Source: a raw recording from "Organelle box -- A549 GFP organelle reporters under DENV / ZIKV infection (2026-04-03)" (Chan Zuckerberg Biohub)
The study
Live A549 human lung adenocarcinoma cells, each well carrying one GFP-tagged organelle marker (LAMP1, NCLN, PNPLA2, RPL36, GOLGA2 or MAP1LC3B), are imaged in 3D by spinning-disk confocal every 6 h in two uninfected wells, one Dengue-virus well and one Zika-virus well per marker.

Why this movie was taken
It is one field of uninfected control well A3, one of 35 fields with this marker (17 uninfected, 9 Dengue, 9 Zika), for comparison with the infected wells. It was not chosen for what it shows and may be uneventful. Left: GFP-tagged PNPLA2 (lipid droplet marker), maximum projection that may not span the cells' whole depth, reduced in size, gamma 0.7, fixed contrast; the brightest parts can saturate. Right: label-free phase, reconstructed from brightfield, one plane. 0.352 µm per pixel. Four frames, at 0, 6, 12 and 18 h after the first; cells can move, divide or detach unseen between them. No added correction for bleaching, drift or focus. Fields of one well may overlap and are not independent replicates.

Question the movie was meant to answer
Without virus, how do the PNPLA2-GFP signal (brightness, distribution, differences between cells) and the cells' number, shape and position compare across 18 h, if they change at all?

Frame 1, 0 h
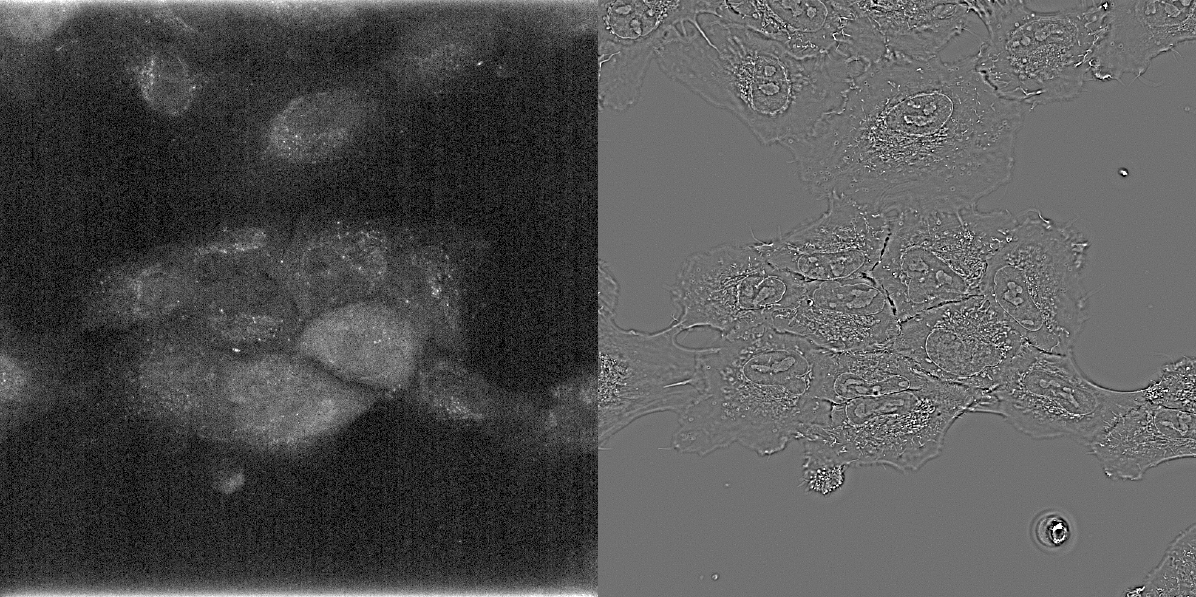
These A549 lung carcinoma cells carry GFP on PNPLA2 (ATGL), the lipase that takes the first fatty acid off stored triglyceride. In other cells, PNPLA2 sits in cytoplasm, in membranes and on lipid droplets, where CGI-58 activates it and G0S2 inhibits it [PMC3198459], so the marker shows where the enzyme sits rather than how fast it works. Flaviviruses such as Dengue and Zika can remodel droplets and draw on their lipids; this uninfected field shows how much the enzyme and cells vary without virus over 18 h.

At the start, the cells are spread and adherent and cover about 60% of the substrate. About ten form a central island with tight seams between neighbours, next to cell-free substrate that leaves room to migrate. Their nuclei are intact, nearly all with clear nucleoli, and granules crowd the cytoplasm around them; some may be droplets, but phase alone cannot identify them.

PNPLA2-GFP is weak and uneven. Many cells hold it as small puncta near the nucleus, probably droplet-bound enzyme. The lower island instead holds two patches of brighter, diffuse signal with few distinct puncta: one is a single cell, the other spans two nuclei with a seam between them. These cells may express more of the protein or hold more of it off droplets, although greater thickness or autofluorescence could contribute at this low signal. The single bright cell has a large, round, evenly grainy nucleus without clear nucleoli, which could be early prophase or just the focal plane; no cell is clearly in mitosis.

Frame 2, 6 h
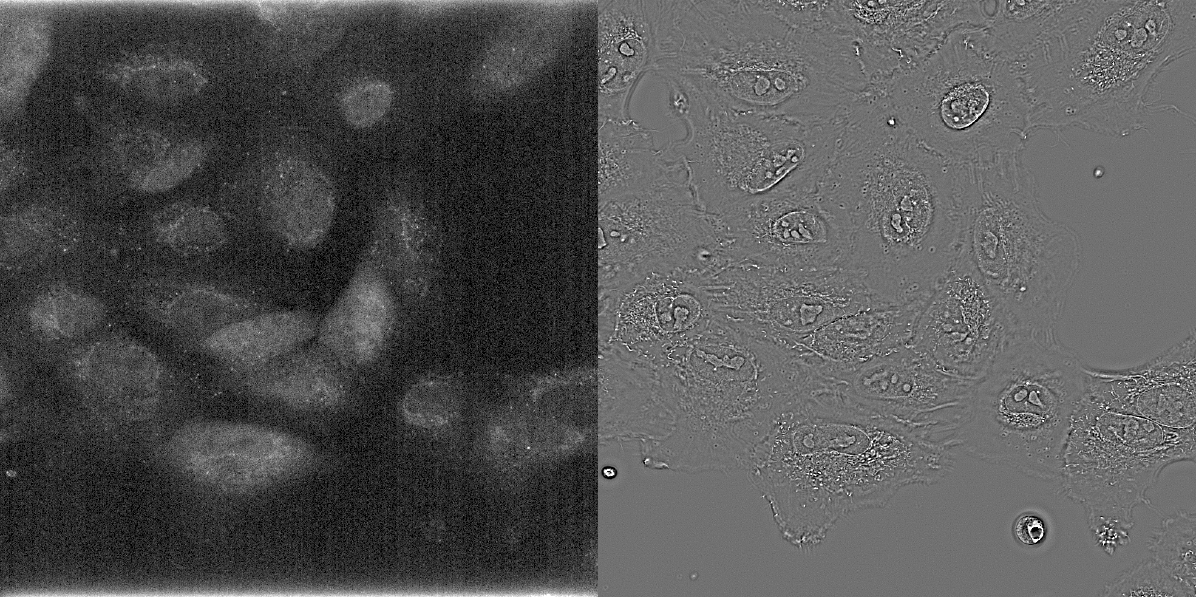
Over these 6 h the A549 cells spread and rearrange from an island into a looser sheet, raising their cover of the substrate from about 60% to 80%. They have filled most of the bare substrate between the island and the cells above and to its left, while the right and lower sides stay open. The sharp seams between island cells are fainter, fitting flatter, overlapping or remodelled contacts, though a different phase plane could also blur them. A cell at the lower margin now extends a protrusion that tapers to a ragged, finely spiked tip, probably from actin-driven spreading, although a still image cannot tell an advancing tip from one left behind. Nuclei appear slightly more numerous, but unseen division and migration into view cannot be separated.

PNPLA2-GFP remains weak. Its brightest puncta are about 40% sparser per area of cell, while diffuse signal again fills several cells, including three within and below the former island. Some enzyme may have left droplets or droplets may have shrunk, but fine phase detail is also slightly softer, so focus could hide puncta. The diffuse signal often overlies nuclei, so cell thickness or autofluorescence may still contribute. Cells have moved too far to match the original bright cells securely.

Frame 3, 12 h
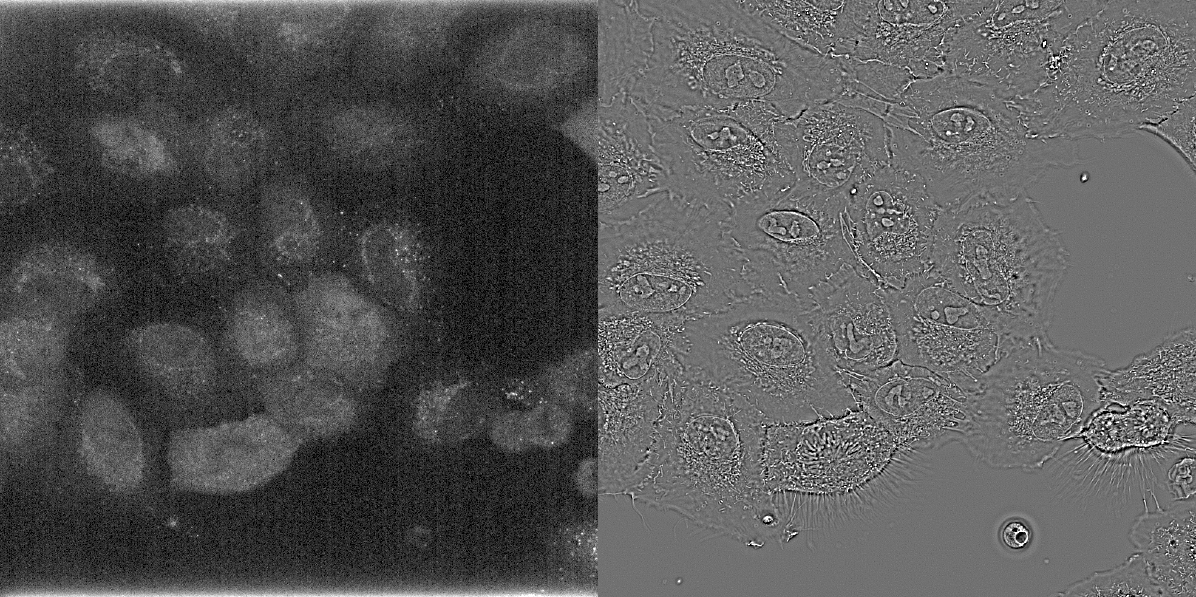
Two A549 cells at the sheet's lower edge contract while the sheet behind them packs more closely. The larger has drawn into a compact, blocky body, leaving straight processes about 10–15 µm long on the bare substrate. These are probably retraction fibres, left where adhesions hold as the cell edge withdraws; cells leave them both in mitosis and when interphase cells round up [PMC10165398]. In place of a nucleus with nucleoli, this cell holds a nucleus-sized patch of short, curved rods. These could be condensing chromosomes, as in prophase or prometaphase, although rod-shaped mitochondria could look similar and no chromosome plate is visible. It is probably the cell that was protruding at 6 h: it lies within a few micrometres of that place, and thin strands join it to remnants where the tip had been. The smaller contracted cell, also fringed with fibres, is waisted into two lobes in both phase and GFP. It could be dividing in two, or be one contracted cell with an indented edge. More nuclei occupy the sheet, from unseen division, migration or both.

PNPLA2-GFP fills the larger contracted cell diffusely to its edges, fitting greater thickness at least as well as enzyme release from droplets; a spread cell in the sheet is slightly brighter, so contraction is not needed for bright diffuse signal. Elsewhere puncta again ring nuclei, notably in a cell on the sheet's right margin. The brightest puncta are nearly as dense as at 0 h and cell seams are sharper, which weakens the 6 h suggestion of droplet loss and favours a focus difference or cell-to-cell variation.

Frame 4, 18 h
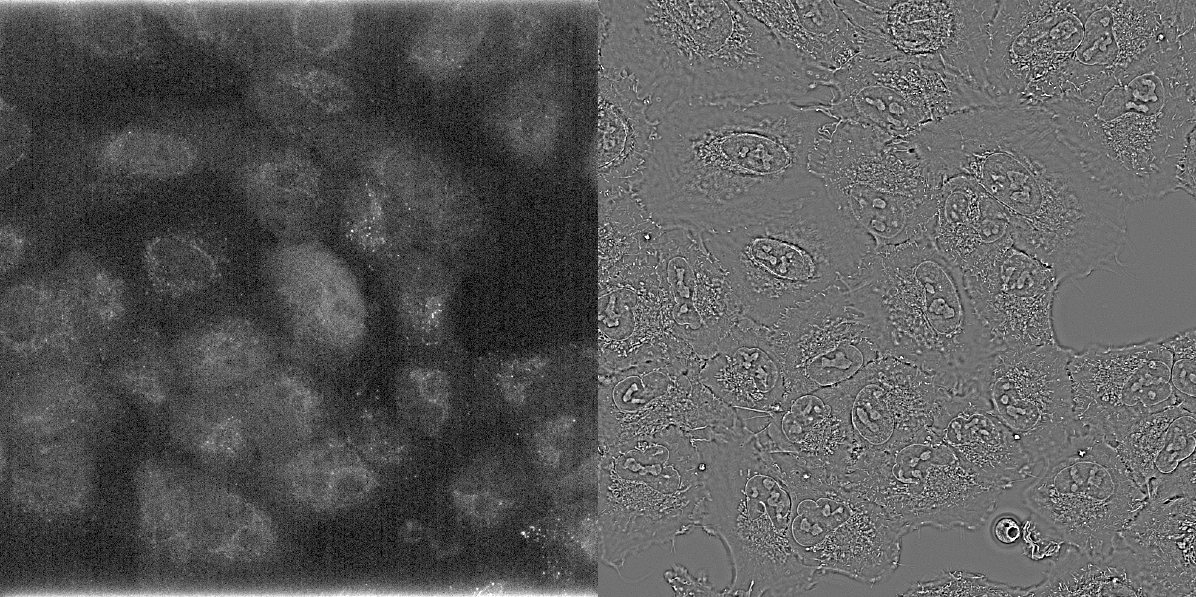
The A549 sheet is closing over its remaining bare substrate, with cover now about 95%: cells occupy most of the former lower gap, while the gap on the right has narrowed. Both contracted cells have been replaced by flat cells with clear nuclei, and the retraction fibres are gone. Two adjacent spread cells with lobed nuclei lie about 20 µm outward of the larger cell's former position, on ground its fibres had crossed. They could be its daughters: dividing cells elsewhere respread along retraction fibres into the mother's old footprint [PMC7614879]. Respreading and migration of neighbours fit too. Higher in the sheet, one outlined cell holds two nuclei smaller than most, as in a recent division or a binucleate cell. Nuclei are again more numerous, so proliferation probably contributes alongside migration. A small round body persists at the lower margin, now beside granular debris, probably from a dead cell.

PNPLA2-GFP stays weak. The uniform bright signal of the contracted cell is gone, as expected if thickness had concentrated it. One oval, spread cell in the sheet stands out with diffuse signal at least as bright, so expression may differ between cells too. Other cells keep puncta around or beside nuclei; those of the two-nucleus cell crowd between and beside its nuclei. Across 18 h, the uninfected cells crowd and rearrange, while the marker varies between cells without a sustained trend.

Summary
These uninfected A549 cells turn open substrate into a crowded sheet by spreading, migrating and probably dividing. At 0 h, an island of about ten cells sits beside broad gaps and cells cover about 60% of the substrate. By 6 h cover is about 80% and most of the space above and to the island's left is closed. At 12 h the sheet is more crowded, and two cells at its lower edge have contracted, leaving probable retraction fibres; one holds rods that could be condensing chromosomes, the other is two-lobed. By 18 h flat cells occupy their positions and cover is about 95%. Visible nuclei rise from about 17 to just over 30 by eye.

In other cells, PNPLA2 starts triglyceride breakdown at droplet surfaces, under CGI-58 and G0S2 control [PMC3198459]. Here the tagged enzyme is weak throughout, as puncta near nuclei in some cells and diffuse in others. The brightest puncta are about 40% sparser per cell area at 6 h and largely recover at 12 and 18 h, which does not support sustained droplet loss. The signal cannot report lipase activity or fat content.

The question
Without virus, PNPLA2-GFP shows no sustained change in brightness or distribution; differences between cells exceed any trend. Diffuse bright cells and punctate cells coexist in all four frames. The cells themselves change clearly: their number roughly doubles, gaps close between 0 and 18 h, and two cells contract at 12 h. The view slid about 17 µm, bringing in cells at one side, but the rise also holds in the ground seen throughout.

The movie answers the cell part clearly for this field, and the marker part only partly. Low signal, slightly softer phase detail at 6 h, uncorrected bleaching and unmeasured thickness could hide modest changes. The 6 h spacing prevents secure tracking and separation of division from migration. One field cannot establish the uninfected baseline: three other uninfected fields also fill in, but their puncta grow sparser per cell area over 18 h, and none shows a dip confined to 6 h.

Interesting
1. The larger contracted cell at 12 h holds a nucleus-sized patch of curved rods and no nucleoli, and two adjacent spread cells lie on its fibre-marked ground at 18 h. This could be mitotic rounding and division, or contraction and replacement by neighbours. Confidence is moderate. Imaging every 5–10 min with a chromatin label would decide.

2. Diffuse signal often overlies the nucleus; at 6 h, one upper cell's signal nearly matches its nuclear outline. It could be nuclear PNPLA2-GFP, free GFP cut from the fusion, or thickness and autofluorescence. The overlap is fairly sure, the cause is not. Single optical sections with a nuclear dye, untagged cells and a GFP immunoblot would test it.

3. Puncta ring the nucleus in some cells and gather to one side in others, and both patterns recur through the movie, so they do not simply follow crowding. At 18 h they crowd between and beside the two small nuclei of one cell. Droplets might collect near the centrosome, but nuclear shape and ordinary cell variation could suffice. Confidence is low. A neutral-lipid dye, centrosome label and brief microtubule disruption would test it.

